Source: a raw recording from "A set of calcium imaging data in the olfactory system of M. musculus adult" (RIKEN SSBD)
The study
Two-photon GCaMP imaging in living adult mice of sensory neurons and of mitral/tufted cells, comparing activity during nasal airflow and during odors at several dilutions.

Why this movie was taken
It is one trial of a concentration series that also includes other dilutions, a guaiacol mixture and a no-odor blank. The mouse is tracheotomized, with artificial sniffing at one cycle per 0.6 s (inferred). Mitral/tufted cells of the olfactory bulb carry GCaMP3 (brighter when calcium rises); the structures are inferred to be their dendrites in glomeruli. Odor: a mixture containing acetophenone, 1:900 (read from the file label; proportions unknown). Stimulus times are not recorded; onset near 55 s is only an estimate from sampled trials of the series, and the end is unknown. Both panels show the same 509 x 24 µm strip. Top: fluorescence, gray. Bottom: dF/F against the mean of 48-53 s, blurred by 4 µm: black no change, red +30%, yellow +80%, white +150% or more, blue -25%, cyan -50%. Frames are 0.106 s apart, each the mean of 3 scans, from 48.0 to 69.8 s of a 73 s recording. No motion or bleaching correction.

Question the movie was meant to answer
Does the signal along the strip change during the trial, and if so where, when, in which direction, and does it follow the sniff cycle?

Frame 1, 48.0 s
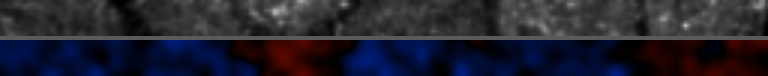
Mitral and tufted cells, the output neurons of the olfactory bulb, each send an apical dendrite into one glomerulus, where sensory axons carrying a single receptor type excite it with glutamate. Periglomerular and short-axon cells, along with granule cells deeper down, restrain that drive. GCaMP3 reports calcium entering these dendrites during spiking and synaptic input, lagging and smoothing the electrical activity. The strip appears to cross about five glomeruli: speckled neuropil, probably dendritic tufts cut in cross-section, is divided by dark gaps that may be periglomerular borders or vessels.

Artificial sniffing draws air over the nose every 0.6 s. In other work, intake of air without odor can excite sensory neurons mechanically and set a rhythm through the bulb [PMC5179112], and different glomeruli peak at different phases of the sniff. The trial asks how an acetophenone-containing mixture adds to, or overrides, that rhythm.

The bulb is probably still in its pre-odor state, yet its glomeruli are not uniform. Calcium in one bright mid-strip glomerulus stands about 5-10% above its own baseline mean, and the glomerulus at one end is raised by about 3%, while the others sit about 5% below theirs. Glomeruli caught at different sniff phases would look like this, but a single frame cannot separate rhythm from spontaneous activity, noise or slight tissue movement.

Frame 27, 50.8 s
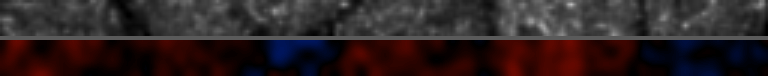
Mitral/tufted dendrites are cycling in two opposed groups, with no sign yet of an odor response. Calcium in the mid-strip glomerulus and the end glomerulus, both raised at 48.0 s, has fallen 2-3% below its mean, while the others have risen by about 4-8%. The reversal is regular: the mid-strip glomerulus crests at 48.5, 49.2, 49.8 and 50.4 s, one sniff apart, and the other group crests about half a sniff later.

That recurrence at the airflow period favors sniff-driven activity over noise as the reason for the earlier mosaic. Because the baseline averages over the cycles, a dip probably marks a trough, not inhibition below rest.

The opposition probably reflects glomeruli receiving sensory drive at different sniff phases, sharpened by periglomerular and short-axon inhibition. Changes spanning whole glomeruli argue against sideways slip, but axial pulsation remains possible.

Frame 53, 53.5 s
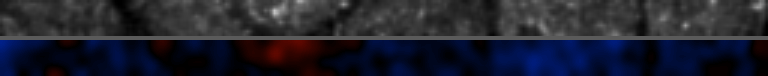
Mitral/tufted dendrites are still cycling with no sustained odor response, and this interval resembles a sequence of activation better than two strictly opposed groups. Calcium in the mid-strip glomerulus, low at 50.8 s, crests at 51.0, 51.5, 52.1, 52.8 and 53.3-53.4 s, about one sniff apart, and is now about 5% above its mean, just past its latest crest of about 9%. Most of its neighbors sit about 1-7% below theirs.

Within each 0.6 s cycle the glomerulus beside the mid-strip one rises first, the next one along follows about 0.1 s later, and the mid-strip and end glomeruli crest about 0.2 s after that. Cycle strength varies. Such staggering probably reflects differences in sensory drive and local inhibition.

The glomeruli fall and recover every sniff, so the present lows are probably troughs, not odor-evoked inhibition.

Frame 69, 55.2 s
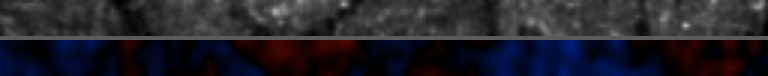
Mitral/tufted dendrites keep cycling at the sniff rate, with no sustained odor response by 55.2 s. Calcium in the mid-strip glomerulus crests at about 53.4, 53.9, 54.6 and 55.1 s and lies below its mean at 54.3 and 54.9 s. Its two neighbors toward the strip's end run opposite: they reach about +8% and +12% at 54.3 s and are about 4-5% low by 54.7 s. These are the largest and fastest reversals so far, yet still a modest modulation, as expected if airflow alone drives the axons weakly.

At 54.9 s the nearer neighbor is raised by about 5% while the farther one is near its mean, which supports staggered drive. A heartbeat is an unlikely source: the only faint sideways tissue jitter away from the sniff rate recurs about 2.8 times per second, not once per 0.6 s.

The end glomerulus's rise of about 2-3% at 55.2 s lies within earlier swings. If odor has begun, it has not visibly recruited these cells; delivery, transduction and GCaMP3 would all add delay.

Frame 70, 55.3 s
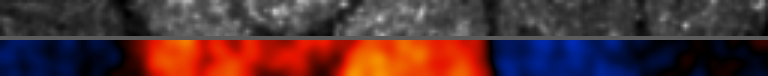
Mitral/tufted dendrites in the middle of the strip have probably begun responding to the odor. Within about 0.1 s, calcium in the nearer neighbor jumps from its mean to about 45% above it. The tissue on the far side of the mid-strip glomerulus reaches about +35%, and the mid-strip glomerulus itself about +25%. Earlier swings stayed within about 12%, and the mid-strip glomerulus had opposed its neighbors, so their large joint rise departs from the resting rhythm. Odor-driven sensory axons probably add enough glutamate to trigger dense spiking. A rise this fast suits a burst near inhalation, but one frame cannot show whether it lasts.

The farther neighbor stays about 11% low and the end glomerulus falls back to its mean. This selectivity fits different receptor inputs, although later sniff-phase activation remains possible. The lows are close to earlier troughs, so they do not demonstrate inhibition. The sharp edge at an unmoved glomerular border argues against tissue movement.

The mid-strip area's two sides differed at 55.2 s, so it may contain more than one glomerulus.

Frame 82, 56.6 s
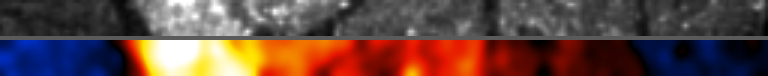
Odor has now recruited mitral/tufted dendrites strongly, confirming a response at 55.3 s, but each glomerulus follows its own time course. In the nearer neighbor, calcium reaches about +130% by 55.7 s, then sinks to roughly +30% by 56.6 s, so its first burst is not repeated. Feedback inhibition or sensory adaptation could explain this. One small spot there stays brighter, perhaps a single dendrite.

The mid-strip area does hold two units. Its outer part peaks near +130% at 55.6 s, dips to about +60% at 56.0 s, and climbs back to about +130%, suggesting renewed drive on the next sniffs. Its inner part dips at 55.7 and 56.4 s and rises at 55.9-56.0 and 56.6 s, about 0.6 s apart, so sniff coupling persists during odor.

The farther neighbor reverses sign. It is held 11-15% low from 55.3 to 55.9 s, about a whole sniff and below every resting trough, then jumps to about +22% at 56.3 s, about twice its largest resting swing, before easing. Early suppression followed by excitation suggests that inhibition, or a loss of input, reaches it before its own odor drive. The glomerulus at the opposite end sinks to about -12% and stays there without a sniff peak, longer than a trough should last, which also favors suppression.

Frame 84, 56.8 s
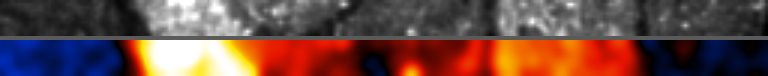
The odor now strongly engages mitral/tufted dendrites in the farther neighbor, on the sniff after its first weak rise at 56.3 s. Calcium climbs across that whole glomerulus from about +10% to +23% and then +43% within roughly 0.2 s, stopping sharply at its borders. This second burst is about double the first, so weaker or later receptor input, or drive building over successive sniffs after the early suppression, is likely.

The nearer neighbor moves the opposite way, sinking from about +30% to +15%, with a patch at or just below baseline. With its first burst spent while its neighbor is still recruiting, odor activity is being redistributed between glomeruli, perhaps sharpened by inhibition between them. Its small spot stays high, suggesting one dendrite lags or escapes the decline.

The outer mid-strip unit holds near +140%, reaching +150% or more in places, while the inner one eases from about +50% to +30%, further separating them. The opposite-end glomerulus remains about 12% low, outlasting these swings.

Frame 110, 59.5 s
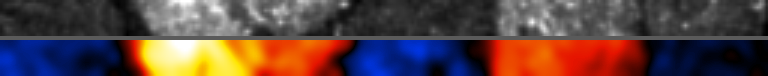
The odor response has split mitral/tufted dendrites into glomeruli held active and glomeruli held low. In the nearer neighbor, the early burst decays smoothly to its mean by about 57.3 s, reaches about -10% by 58.2 s and -13% by 59.5 s, without visible sniff peaks. Its resting cycle of about 6% either side of the mean has shrunk to under 1%, so this is more than a trough. Lateral or feedback inhibition through periglomerular, short-axon or granule cells is possible, but so is reduced sensory glutamate: in other work, suppressed calcium in mitral/tufted dendrites was nearly always accompanied by suppressed glutamate input [PMC8059884]. Its small spot fades to the mean by 58.2 s, so that possible dendrite lagged the decline. The opposite-end glomerulus also stays about 10-13% low with its cycle nearly gone.

The farther neighbor remains active, swinging between about +25% and +65% each sniff, so its rise was not one large sniff burst. The inner mid-strip unit swings roughly oppositely, between about +15% and +50%, so sniff phasing continues at larger amplitude than at rest. The outer unit eases from around +140% to swings between about +95% and +125%, suggesting slow adaptation with drive continuing.

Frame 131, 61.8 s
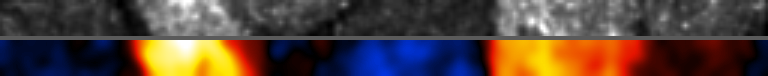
Mitral/tufted dendrites keep the odor-set split until about 61.3 s, when drive to the inner mid-strip unit falters. Calcium there swings between about +15% and +50% each sniff, then falls to about its mean by 61.8 s across the whole unit, with no crest when one was due. Fading sensory input or growing inhibition is likely. The adjoining outer unit still swings between about +80% and +125%, so decline is not yet general.

The farther neighbor peaks at about +55-65% every sniff, near 59.9, 60.5, 61.0 and 61.7 s, and drops to about +25-30% between, while the inner unit crests in those gaps. These swings fit odor drive still gated by the sniff at different phases. The end glomerulus weakly follows the farther neighbor, unlike its resting pairing with the mid-strip glomerulus, so odor has shifted the phase of one or both.

The nearer neighbor stays about 13-15% low, consistent with continuing suppression. The opposite-end glomerulus lifts from about -9% to -3% from 61.4 s on, just as the inner unit falters. Three other odor trials of the series also change course near 61.2-61.5 s, so the odor supply may be ending.

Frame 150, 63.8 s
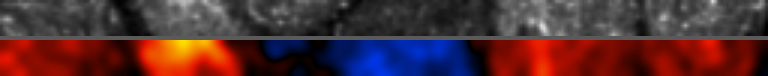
The mitral/tufted population is reorganizing: its strongest odor responses are weakening as both end glomeruli become active. The outer mid-strip unit falls from about +100% to +45%, and the farther neighbor's dips deepen to about +20%. Because several glomeruli change within about a second, fading odor is the simplest cause; sensory adaptation or shifting inhibition could contribute.

The opposite-end glomerulus rises from about -4% to +13% by 62.1 s and reaches +17% by 63.8 s, staying above its mean and cycling once per sniff again. This suggests release from inhibition, perhaps with rebound, or returning sensory input. The end glomerulus turns on as well, jumping from about +4% to +25% between 62.1 and 62.4 s, then swinging each sniff between about +10% and +35%. It is therefore phasic, not tonic; delayed sensory drive or disinhibition is likely.

The inner mid-strip unit hovers between about +3% and -10%, so its drop at 61.8 s was more than one deep trough. It still recovers slightly when the farther neighbor dips, near 62.5, 63.1 and 63.8 s, so sniff phasing persists. The nearer neighbor remains about 15% low without a cycle, so the network has not returned to rest.

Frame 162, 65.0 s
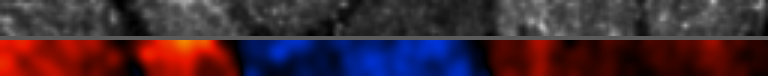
The sniff rhythm shows clearly in the mitral/tufted dendrites, as a sequence that repeats about every 0.6 s. The farther neighbor peaks first, at about 64.1 and 64.6 s. The outer mid-strip unit follows at 64.2 and 64.7-64.8 s, while the opposite-end glomerulus dips to about +9% and then rebounds to about +26%. These reversals suggest that sniff-timed drive and local inhibition still shape calcium; the ordered lags within each cycle make a simple tissue pulsation an unlikely source.

Compared at matching phases, the farther neighbor falls from about +20% to +15% to +9% at 63.8, 64.4 and 65.0 s. The end glomerulus eases more gently: its crests go from about +27% to +24% and its troughs from about +13% to +9%, so it stays active on every sniff. Waning odor or adaptation is likely for the farther neighbor. The opposite-end glomerulus keeps its peaks, so decline is not uniform; its rhythmic swings suggest that phasic sensory drive has returned, not just tonic release from inhibition.

The inner unit moves between near its mean and about -10%, while the nearer neighbor stays about 15% low without a cycle, consistent with persisting suppression.

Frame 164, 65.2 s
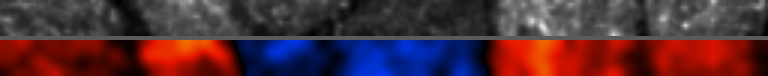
Mitral/tufted dendrites in the farther neighbor fire into another sniff cycle on schedule. Calcium there climbs from about +9% to +27% within 0.2 s, about 0.6 s after its 64.6 s peak. A third rise at this spacing strengthens the case for sniff-timed drive. The gain is strongest around a bright cluster of dendrites, reaching about +45%, and only about +20% in tissue beside it, so tufts sharing one glomerulus may differ in drive or excitability.

The end glomerulus rises too, from about +9% to +21%, repeating its own sniff-linked peaks. The opposite-end glomerulus falls from about +21% to +14%, heading toward its expected trough, while the outer mid-strip unit holds near +26-28%.

The inner unit and nearer neighbor stay about 10-15% low through this burst, consistent with continued suppression or weak sensory input, and hard to explain by uniform tissue movement.

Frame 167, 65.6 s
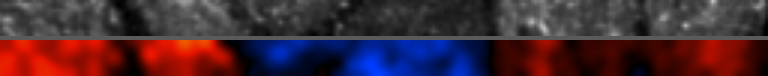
Mitral/tufted activity passes from one set of glomeruli to another within about half a sniff. The farther neighbor, raised at 65.2 s, falls to about +10%. The end glomerulus holds through 65.4 s before declining, so it probably lags slightly. The outer mid-strip unit peaks at 65.4-65.5 s, while the opposite-end glomerulus reaches its trough of about +5-10% at 65.4 s, then climbs to about +30% by 65.6 s, fastest in the last 0.1 s.

That peak and trough arrive about 0.6 s after those at 64.8 s, supporting staggered sniff-locked sensory drive shaped by local inhibition. The ordered handover fits this better than an aliased heartbeat, but the farther neighbor's fall is quick for GCaMP3, so some axial pulsation remains possible. Its bright dendritic cluster stays highest, perhaps from stronger drive.

The nearer neighbor remains 15-20% low without a clear peak, and the inner unit moves only slightly toward its mean, so suppression or weak input continues there.

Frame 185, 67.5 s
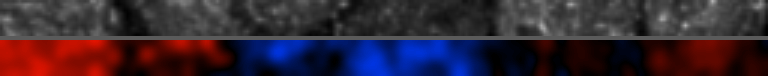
Mitral/tufted dendrites are losing the odor-driven calcium while sniff-linked cycling persists, so the network is shifting back toward its airflow rhythm. In the outer mid-strip unit, calcium declines from about +23%, with crests near +30% at 66.0 s, to about +8%. The farther neighbor peaks at about +20% at 65.9 s, then reaches only about +8% near 66.4 s and +5% near 67.0 s. Fading odor or sensory adaptation probably explains both.

The end glomerulus instead repeats peaks of about +24% at 65.9, 66.5 and 67.2 s, falling to about +8-10% between, while the opposite-end glomerulus swings in antiphase to peaks of about +20-24%. The farther neighbor crests about 0.1 s before the end glomerulus in each cycle. Their sustained order and opposition fit airflow-timed drive at different phases.

The inner unit approaches its mean at the end glomerulus's peaks, a return of their resting pairing. The nearer neighbor stays about 15% low without visible cycling, so suppression or weak input outlasts the waning excitation there. Slow drift is an unlikely cause, since in the no-odor trial the same glomerulus stays near its mean at this time.

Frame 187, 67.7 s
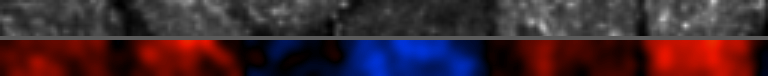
Mitral/tufted dendrites pass through another sniff-timed handover, with little odor drive left. Calcium in the end glomerulus climbs from about +8% to +23% in 0.2 s, roughly 0.6 s after its 67.2 s peak, while the opposite-end glomerulus falls from about +22% to +12%. The farther neighbor makes its gain in the first 0.1 s and then levels off near +8-9%, whereas the end glomerulus keeps rising. This supports the slight lag suggested at 65.6 s, probably from sensory input arriving at a different sniff phase.

The farther neighbor's renewed rise, after a crest of about +5% near 67.0 s, means its near-mean level at 67.2 s was partly a matter of sniff phase, not a steady loss of drive. The outer mid-strip unit gains from about +8% to +15%.

The inner unit moves from about -9% to -2% as the end glomerulus rises, again hinting at their resting pairing. The nearer neighbor stays about 15% low and does not move with this cycle, so suppression or weak input remains likely.

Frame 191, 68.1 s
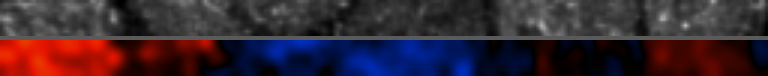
Mitral/tufted dendrites complete the sniff handover, with glomeruli switching in sequence rather than together. The farther neighbor falls first, reaching about 5% below its mean by 67.9 s and back to its mean by 68.1 s. The end glomerulus holds near +23% through 67.8 s, then drops to about +8%, again lagging by roughly 0.1-0.2 s. The opposite-end glomerulus bottoms near +9% at 67.8 s, about four sniffs after its 65.4 s trough, then reaches about +28%, mostly within 0.1 s. That abrupt gain across the whole glomerulus fits a synchronous burst of sensory input, though axial pulsation is not excluded.

With the farther neighbor now swinging around its pre-odor mean, its odor drive has probably largely ended. The inner unit sinks to about -8% as the end glomerulus falls, strengthening their returning resting pairing. The outer unit eases from about +17% to +7%.

The nearer neighbor lifts from about -15% to -11% at 68.0 s, as the opposite-end glomerulus rises, its first visible step after nearly ten seconds of flat depression. That is when its resting peak would fall, so weak sniff-timed input may be returning.

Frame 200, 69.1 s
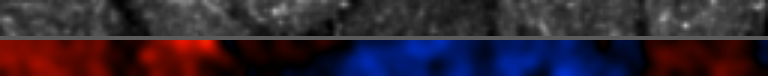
Mitral/tufted dendrites run through almost two more sniff cycles, and several glomeruli now cycle around their mean much as they did at rest. Calcium in the opposite-end glomerulus peaks at 68.1 and 68.7 s (about +27%) and falls to about +12% at 68.4 and 69.0 s, a swing about twice its resting size on a raised level. The outer mid-strip unit swings against it, reaching about +15-17% at 68.3 and 69.0 s.

The inner unit climbs to about +5% at those same moments, dipping to -5% between. This matches its resting swing, so its airflow drive has essentially recovered in strength. Its first rise accompanies the end glomerulus's crest of about +22%, further supporting their returning pairing; the end glomerulus reaches only about +12% at 69.0 s, a weaker cycle.

The farther neighbor swings from about -7% to +3% and back to -9%, near its resting amplitude and consistent with spent odor drive. The nearer neighbor lifts from about -13% to -6% at 68.6 s and sinks to -11%, a clear sniff-timed swing one cycle after its 68.0 s step. It therefore regains rhythm before it regains its resting level, as if input were returning beneath lingering suppression.

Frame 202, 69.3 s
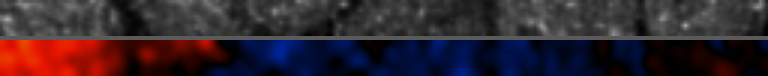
The mitral/tufted network makes another sniff handover on schedule, and the long-depressed glomerulus takes part. In the opposite-end glomerulus, calcium climbs from about +14% to +28% over 0.2 s, a third peak about 0.6 s after those at 68.1 and 68.7 s. The outer mid-strip unit eases from about +13% to +6%, and the inner unit drops from near its mean to about -7% as the end glomerulus falls to about +2%, keeping their resting pairing. Staggered airflow drive, sharpened by local inhibition, probably explains this.

The nearer neighbor lifts from about -11% to -5%, mostly within the first 0.1 s. This is its third lift at one-sniff spacing, after 68.0 and 68.6 s, so sniff-linked input is reaching it again beneath a depression that is easing. The farther neighbor stays near -9% and begins to recover to about -4% only at the end, consistent with its later place in the resting order.

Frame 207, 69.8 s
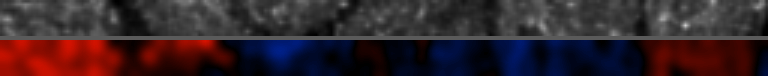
Mitral/tufted dendrites finish the trial in an airflow cycle that recovers most, but not all, of the resting order. Calcium in the nearer neighbor had lifted by 69.3 s. The farther neighbor then peaks just above its mean at 69.4 s, and the end glomerulus and inner unit crest together at 69.5-69.6 s (about +20% and +4%) before falling. The outer unit is the exception: it crests with them at about +15%, whereas at rest it rose with the opposite-end glomerulus, nearly half a sniff away. The opposite-end glomerulus sinks to about +8% at 69.6 s and is climbing again by 69.8 s.

The nearer neighbor then lifts again, from about -10% to -2%, with patches just above its mean, about 0.6 s after its last lift. Each lift since 68.0 s has reached higher, so its depression is wearing off sniff by sniff.

Staggered sensory drive probably sets this order, since tissue pulsation would not readily reproduce it. The inner unit and farther neighbor have regained their resting swing, while the nearer neighbor's is about half of its own. Both end glomeruli swing about twice as much as before on raised levels. Lingering adaptation, altered inhibition or changed input could explain these offsets.

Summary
Mitral and tufted cells receive sensory-axon glutamate in their glomerular dendrites, under restraint from local inhibitory neurons. From 48.0 to 55.2 s their calcium swung by about 5-10% every 0.6 s, at different phases in different glomeruli, consistent with artificial airflow driving each at its own moment. From 55.3 s, probably because odor had arrived, dendrites in the mid-strip units and nearer neighbor rose sharply. The outer mid-strip unit reached about +140%. The nearer neighbor reached about +130% at 55.7 s, crossed its mean near 57.3 s and settled 10-16% below it. The farther neighbor was first held 11-15% low for about one sniff, rose weakly at 56.3 s and strongly at 56.8 s, then cycled at about +25-65%. The opposite-end glomerulus was held low until about 61.4 s. Then several glomeruli changed within a second: the inner unit lost its response and both end glomeruli became active. Main responses waned after that. By 69.8 s timing was mostly as at rest, except in the outer unit, and swing size had returned in the inner unit and farther neighbor but not elsewhere.

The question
Yes, the signal changes. Strong increases begin at 55.3 s in mid-strip and the nearer neighbor (56.6 s shows them), later increases reach the farther neighbor (56.3-56.8 s) and both ends (about 62 s), and the nearer neighbor falls below its mean (59.5 and 67.7 s show this), as does the opposite-end glomerulus until about 61.4 s. The signal follows a 0.60 s cycle before, during and after the response, the same period in the no-odor trial, with stable lags between glomeruli at rest; only the suppressed glomeruli nearly lose it. Sniff times are unrecorded, so locking is inferred from the matching period. The no-odor trial shows only small transients after 55 s, up to about +33% in the nearer neighbor and +27% in the outer unit, perhaps residual odor or a change in airflow, and no lasting depression. Odor therefore explains most of this response. Changes near 61.2-61.5 s recur in three other odor trials, which suggests odor ended about then, roughly six seconds after onset.

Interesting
First, the nearer neighbor's burst became a depression from about 57.3 s, flat and without a sniff cycle until 68.0 s, when small sniff-timed lifts returned and grew. It recurs in all four odor trials examined and not in the blank, so drift is unlikely. Recurrent or lateral inhibition could silence an initially driven glomerulus, but in other work suppressed mitral/tufted calcium nearly always came with suppressed glutamate input [PMC8059884]. I am confident in the sequence, not in the cause. Imaging glutamate and sensory terminals there, and blocking GABA receptors locally, would separate these.

Second, the opposite-end glomerulus shifted from low to persistently raised around 62 s, with its sniff swing doubled. The shift appears in the 1:2700 and guaiacol trials too, and weakly in the 1:100 trial. Release from inhibition, rebound or slow sensory input could cause it. Confidence is high for the reversal, low for the cause. Recorded odor offset and varied pulse length would test it.

Third, odor changed sniff phase selectively. The inner unit and end glomerulus crested within about 0.02 s of each other at rest, about 0.28 s apart during odor, nearly opposite, and together again at the end. The outer unit moved from the opposite-end glomerulus's phase to theirs and had not returned; its resting phase also differs among trials. In the blank all phases stayed fixed. Confidence is high for the shifts, low for the mechanism. Sniff recordings and several sniff rates would test it.

